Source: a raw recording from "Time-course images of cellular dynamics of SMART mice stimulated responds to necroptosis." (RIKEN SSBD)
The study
Primary peritoneal macrophages and embryonic fibroblasts from transgenic mice expressing SMART were filmed untreated or with cell-death stimuli, some with a RIPK3 inhibitor or on Ripk3 or Mlkl knockout backgrounds. SMART is an ECFP/Ypet FRET sensor built on an MLKL fragment; its FRET/CFP ratio is designed to rise with RIPK3-MLKL activation.

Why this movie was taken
It is the untreated condition, wild-type peritoneal macrophages without any stimulus, for comparison with the treated recordings. DeltaVision widefield, 60x oil, 37 C. Left, grey: summed CFP + FRET fluorescence. Right, same cells: hue is FRET/CFP ratio relative to the median of bright pixels in the first two frames (blue 0.8 or less, cyan 0.95, green 1.1, yellow 1.25, red 1.4 or more); brightness follows the left panel, and pixels too dim for a ratio are grey. Hue is unreliable in dim areas and at moving edges; slow field-wide drift can be bleaching, which is not corrected. Background subtracted per frame, lightly smoothed, fixed contrast, gamma 0.7. Small crop enlarged 2x, 0.107 µm/pixel, each panel about 42 µm wide. 30 frames, listed as 5 min apart (0 to 145 min, no timestamps to confirm), an excerpt with unknown start from an 80-frame recording. No clock or scale bar.

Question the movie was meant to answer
Without a stimulus, do the FRET/CFP ratio and the shape of the cells change over time, and if so in which cells?

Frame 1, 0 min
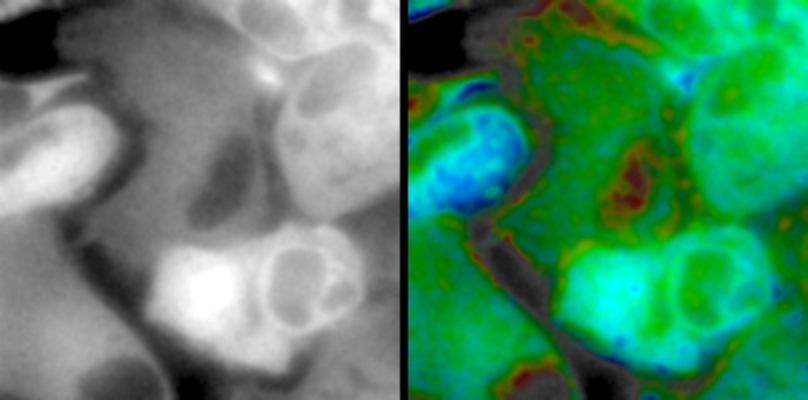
These are living peritoneal macrophages, packed close together, each carrying SMART, a reporter of the necroptosis pathway. When that pathway is triggered, RIPK3 phosphorylates MLKL, which oligomerizes and permeabilizes the plasma membrane; in other work, cells then swell and burst. SMART's MLKL fragment is designed to convert RIPK3-MLKL activation into a higher FRET/CFP ratio. In healthy cells caspase-8 helps hold RIPK3 in check, so these unstimulated cells test whether the ratio and cell shape stay steady without a death signal.

At the start, the cells look intact. The sensor fills the cytoplasm and is weaker in the nuclei, which stand out as darker ovals with clear outlines, and no cell shows ballooning or loss of its contents. A broad, dim cell in the centre is probably spread thin, while its brighter neighbours are probably thicker, express more sensor, or both. Most cytoplasm sits near the baseline ratio, but the elongated bright cell at the left edge reads clearly lower, so cells differ before any time has passed. The high values in the central cell's nucleus and along thin margins fall where signal is weak, and are poor evidence of RIPK3-MLKL activation. One frame cannot show whether any ratio is changing.

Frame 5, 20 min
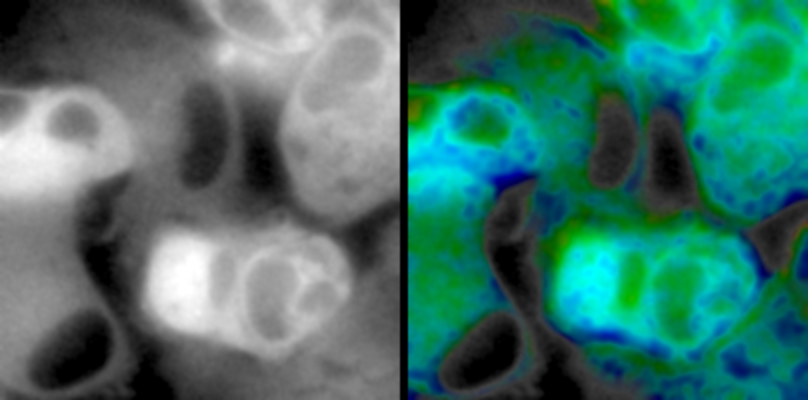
The macrophages are remodelling their edges and contacts, as living, motile cells do, with no sign of necroptosis. The left-edge cell broadens, its nucleus becomes distinct, and its tip advances against the central cell. It also closes the dark gap that separated it, until 10 min, from a dimmer neighbour whose own nucleus is cut by the field edge, so these are two cells meeting. The central cell's nucleus moves about 4 µm away from the bright lower cells, its edge sends a thin projection across the gap beside it by 15 min, and a dark gap widens between it and the large round neighbour. These changes probably reflect actin-driven protrusion and retraction. The lower cells become more compact but keep their sensor, and none balloons or empties.

The ratio falls slightly across most cytoplasm by 5 min, together with an abrupt loss of overall brightness, and partly recovers by 15 min. A shared, partly reversible step suggests a focus or background change rather than signalling, and bleaching alone would not recover. The left-edge cell dips with the rest and returns to its starting value by 20 min, still below its neighbours. The central nucleus loses its high reading as it dims, supporting the earlier caution.

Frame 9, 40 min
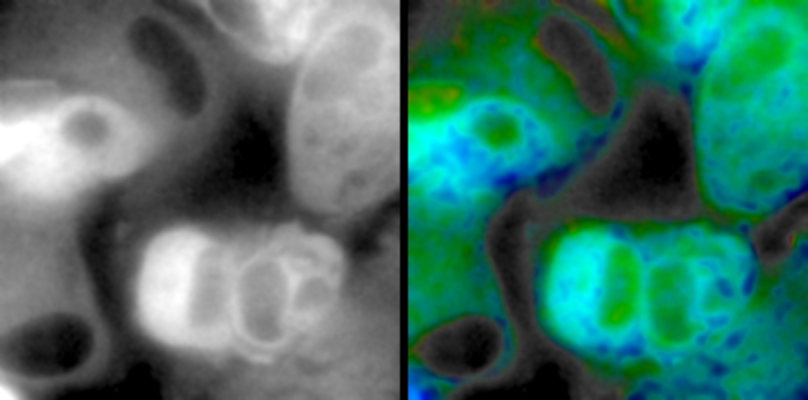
The central macrophage is withdrawing from the space between its neighbours and shifting its body away from the bright lower cells. Its nucleus travels about 8 µm in 20 min, twice as far as in the interval before, tilting and bending slightly as it goes, while the cytoplasm below it thins from 25 min onward and the dark gap opens into a broad triangle. A faint veil of sensor remains there, so part of the cell may still be attached as a very thin sheet. Actomyosin contraction at the trailing side, pulling the nucleus along, probably drives this. Rupture is unlikely, because the signal falls only on that side and the cytoplasm around the nucleus stays filled.

The ratio gives no sign of RIPK3-MLKL activation. Most cytoplasm holds near its 20 min level, and the left-edge cell rises very slightly to 35 min and slips back by 40, always below baseline. The central cell reads slightly higher, but mainly where it is dim and moving. From 30 min very bright cytoplasm pushes in at the field edge beside the left-edge cell, probably the body of its neighbour. The bright lower cells stay compact and full; the wider nuclear profile in one probably reflects turning or a shift in focus.

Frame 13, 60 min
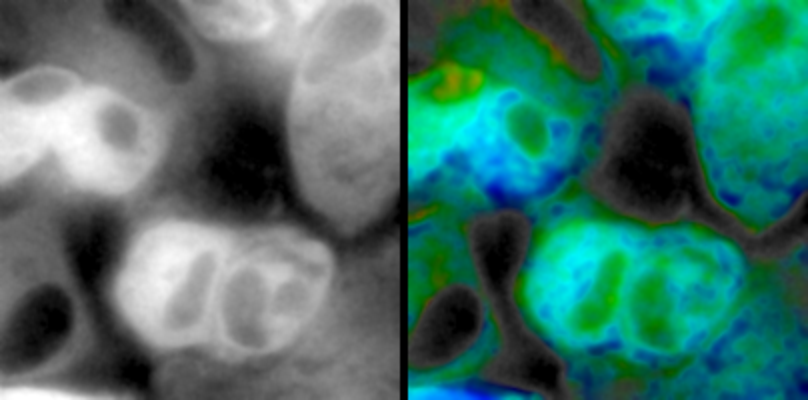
The macrophages keep crawling and reshaping, and nothing suggests that RIPK3-MLKL is switching on. The lower bright cell pushes a small point toward its dim left neighbour from 45 to 55 min; by 60 min the point is absorbed into a broader, rounder front about 2 µm further out. Its brightest cytoplasm dims as it widens and its nucleus tilts, so it is probably flattening, not leaking. The central cell is still withdrawing, but more slowly, its nucleus moving about 3-4 µm. Another very bright macrophage edges into the field below the dim left cell, first as a sliver and then as a broad margin.

At the left edge, the neighbouring cell's nucleus comes fully into view from 45 min, and a notch deepens between the two nucleated lobes from 50 min. This outer nucleus is probably the one that lay cut by the field edge from the start, and its cell was then separated from the inner one by a gap, so the lobes are two touching cells rather than one binucleate cell.

Cytoplasmic ratios stay near or below baseline, and the incoming cell reads as low as the inner left-edge cell. The high patch over the outer nucleus does not spread into the cytoplasm, so it is weak evidence of activation.

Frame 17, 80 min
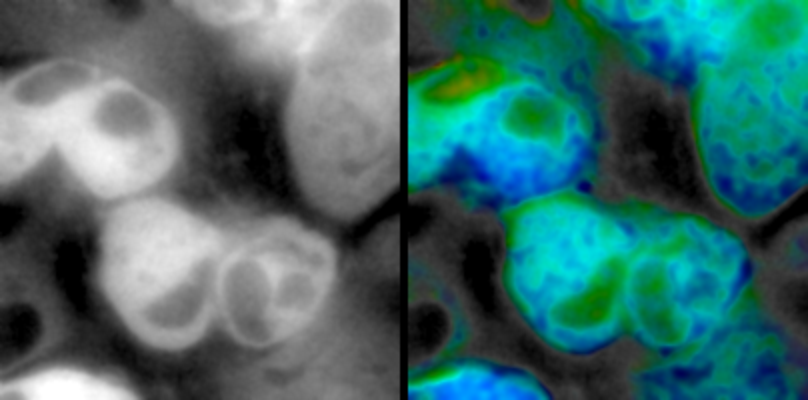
The lower left bright macrophage is polarising and moving its front toward the left-edge pair. The shoulder facing the inner cell advances about 3 µm, mostly by 75 min, until the two margins meet, while the side facing the dim left cell gains little more than 1 µm. Its nucleus slides to the opposite end and bends into a crescent, leaving a broad cap of cytoplasm in front. Actin-driven spreading, with the nucleus pushed rearward, probably explains this. The cell looks larger and slightly dimmer, so mild swelling is possible, but it keeps its sensor and a sharp nuclear outline while its ratio does not rise, which argues against necroptosis.

Neighbours exchange space too. The central cell's nucleus nears the field edge as a bright upper cell spreads into the space beside the large round cell, and the very bright cell below the dim left cell pushes further in. The dim left and lower right cells fade at their margins, probably by thinning or retracting, though focus could contribute.

The inner left-edge cell reads slightly lower from 70 min, but so does the rest of the field by about the same amount, so this is not a response of that cell. The high patch lengthens with the outer nucleus's profile but stays out of the cytoplasm, so it remains poor evidence of RIPK3-MLKL activation.

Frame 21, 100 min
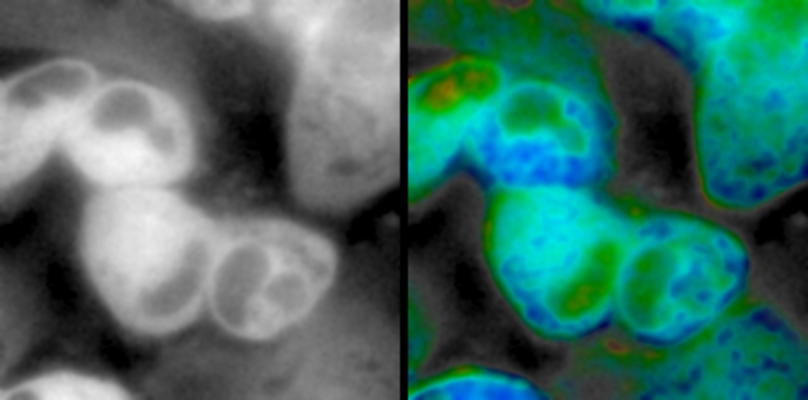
The lower left macrophage keeps creeping toward the left-edge pair, and its contact with the inner cell becomes broad and flattened. Its front and its nucleus-bearing rear both shift about 1-2 µm in that direction, while a small point at the rear appears at 95 min and is gone by 100. This suggests whole-cell translocation, probably with adhesions releasing behind, rather than the mild swelling I considered earlier. The inner cell shortens along its pressed side. From 85 min its nuclear profile gains a smaller extension, probably a bend or lobe of the nucleus, although a vacuole is possible.

The dim left cell appears to withdraw, its dark nuclear oval leaving the field by 100 min, and the upper bright cell pulls back from the central gap. The very bright cell at the lower field edge stops advancing and begins to draw back, showing part of its nucleus from 95 min.

The lower left cell's cytoplasm stays just below baseline, moving only with the small fluctuations shared across the field; its higher patch stays in the dimmer nucleus. The inner left-edge cell and the bright edge cell both remain low. With sensor retained and cells intact, RIPK3-MLKL activation remains unsupported.

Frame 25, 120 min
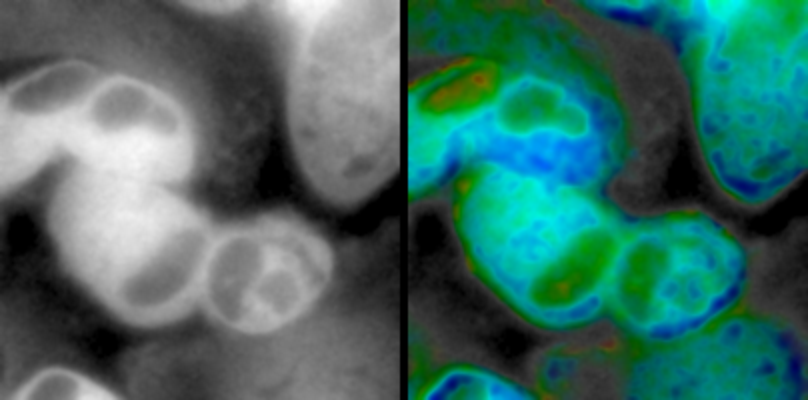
The lower left macrophage is crawling into the recess beneath the left-edge pair and lengthening as it goes. Its outer margin advances about 3 µm, about a third of that after 115 min, while its rear stays against its right neighbour. The contact with the pair tilts as the front slides along it, and the nucleus straightens from a crescent into a broad bean. Asymmetric actin-driven protrusion, with less pressure on the nucleus, probably explains this. The cell keeps its sensor and an intact outline, so nothing points to necroptotic swelling.

The two cells of the left-edge pair keep different ratios where they touch, as expected if their sensor pools do not mix. The inner cell's smaller nuclear extension stays continuous with the main nucleus and similarly dim, supporting a lobe rather than a vacuole. The very bright cell at the lower field edge has largely drawn out of view, still full of sensor and still low in ratio.

A faint, granular film, already traceable earlier in the central gap, spreads toward the large round cell and leaves a narrower dark strip, perhaps as a thin lamella. Cytoplasmic ratios remain near or below baseline, and the high patches still follow dim nuclei, giving no evidence of RIPK3-MLKL activation.

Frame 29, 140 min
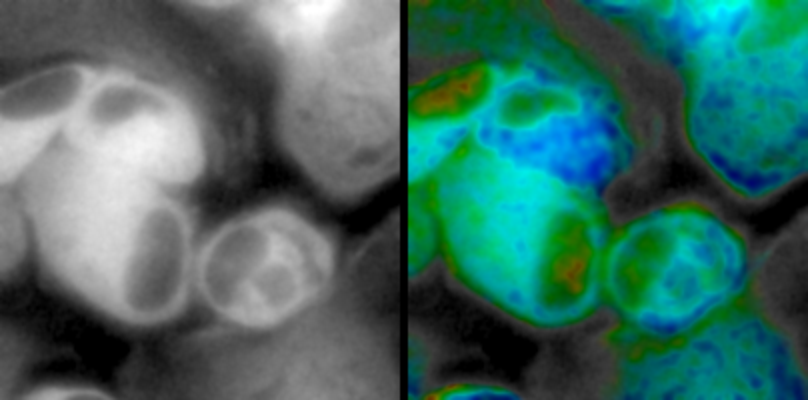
The lower left macrophage wedges between the left-edge pair and a dim cell that comes in at the field edge from 130 min, while its rear begins to part from its right neighbour. Its outer margin gains about 2-3 µm, mostly by 130 min, then spreads up beside the pair, and a narrow gap opens behind it by 135-140 min. Forward protrusion with weakening rear adhesion probably explains this. The nucleus swings nearly upright by 135 min but stays at the rear, perhaps turned by the changing cell shape.

The boundary between the pair's two cells now shows as a distinct curve. The inner cell bulges toward the central gap, and its nuclear extension merges into a tapering profile, again favouring a lobe over a vacuole. The bright cell at the lower field edge has almost left.

The inner cell's ratio stays low and slips very slightly, while the lower left cell's cytoplasm rises by a similarly small amount, so their contrast grows. Neither change approaches a RIPK3-MLKL response: the lower left cell is still below baseline. Its nucleus reads higher at 140 min as it dims, but its cytoplasm does not follow to any such degree; the bright cells retain sensor, and none balloons.

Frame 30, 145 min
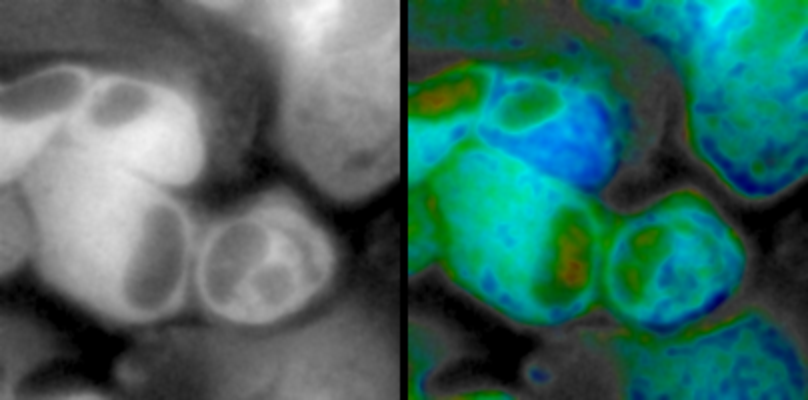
The macrophages end this excerpt still exchanging space, with no necroptotic change. The dim lower right cell appears to pull its thin margin away from beneath the small round macrophage, opening a dark gap, and ends in a small, brighter rounded tip; a fine edge farther out disappears. The round cell again shows a faint, blunt cap toward the central gap. Similar caps came and went there between 120 and 140 min, which fits repeated ruffling or a thin lamella better than a necroptotic bleb, and the cell does not swell overall. Its rounded inner compartment and curved dim band persist, probably vacuoles or nuclear lobes.

The inner left-edge cell's nucleus now shows a compact oval, so its tapering lobe has retracted or turned out of focus. That cell's low ratio persists, while the lower left cell's high patch remains nuclear.

Over 145 min, most cells changed shape through movement, and neither ratio nor morphology supported RIPK3-MLKL activation. The inner cell read low from the first frame and fell only slightly over the recording, much of that together with the rest of the field; its low level, more than any change, sets it apart, and the cause is unresolved.

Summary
SMART reports RIPK3-MLKL activation, the pathway that permeabilizes the plasma membrane in necroptosis, as a rising FRET/CFP ratio. In these unstimulated macrophages the pathway shows no sign of switching on, while the cells remain motile. Cytoplasmic ratios fall slightly by 5 min with an abrupt change in overall brightness, probably from focus or background, partly recover, then mostly stay near or below baseline. The broad central cell withdraws, fastest from 20 to 40 min, its nucleus travelling with it, and leaves a gap between its neighbours. Two left-edge cells, separate at first, come into contact by 15 min; the outer one's nucleus comes fully into view from 45 min. The lower left macrophage flattens by 60 min, polarises by 80 min with its nucleus at the rear, then crawls along the pair through 140 min. A very bright cell enters at the lower field edge from 35-40 min and withdraws after about 90 min. Actin-driven protrusion and rear release probably drive these movements, though neither was imaged. Bright cells that stay in view keep their sensor, and none swells and empties.

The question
Shape is answered clearly: most cells change, especially the central cell (0-60 min), the lower left cell (45-140 min) and the left-edge pair (throughout). They reshape by moving and spreading, without necroptotic ballooning.

The ratio is answered for the cells in view: none shows a sustained cytoplasmic rise. Apart from the early shared fall, and a smaller shared one at 70 min, most cytoplasm changes by only a few percent. The inner left-edge cell is low from 0 min, about 0.93 of baseline, and ends near 0.89, no larger a fall than the field's; the bright cell at the lower field edge is equally low. Only after 120 min does the inner cell diverge slightly from the lower left cell, which edges up. High values sit mainly in dim nuclei and margins, including the lower left nucleus at 140-145 min, without a matching cytoplasmic rise. In another untreated recording of this dataset a living cell likewise keeps a high-reading nucleus over low cytoplasm. In a BV6 + zVAD recording, by contrast, a cell's ratio rises throughout from about 1.0 to 1.4 within some 20 min and its sensor is then lost. Few cells, some leaving the field, and uncorrected bleaching limit the conclusion.

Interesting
1. The inner left-edge cell keeps a lower ratio than its touching neighbours from the start, and so does the bright cell at the lower field edge. Sensor cleavage, a different sensor conformation, pH or chloride effects on Ypet, or autofluorescence could explain it. Brighter areas tend to read lower here, so thickness or background correction may contribute, but the lower left cell is similarly bright and reads higher. The difference is fairly certain; its cause is not. Acceptor photobleaching, separate channel traces and a non-responsive sensor control would help.

2. The small round macrophage at lower right holds rounded compartments and bright partitions from 0 to 145 min. They could be nuclear lobes, vacuoles or engulfed material; engulfment was not seen, and I am unsure which applies. A DNA dye with membrane and lysosome markers, imaged by confocal, would distinguish them.

3. The lower left macrophage's nucleus bends, moves to the rear and turns as the cell follows its neighbours' margins. Contact may help orient polarity, with the nucleus passively deformed. The movement is clear; guidance by contact is a guess. Filming isolated and touching cells with actin and nuclear markers, with and without Arp2/3 or myosin II inhibitors, would test this.

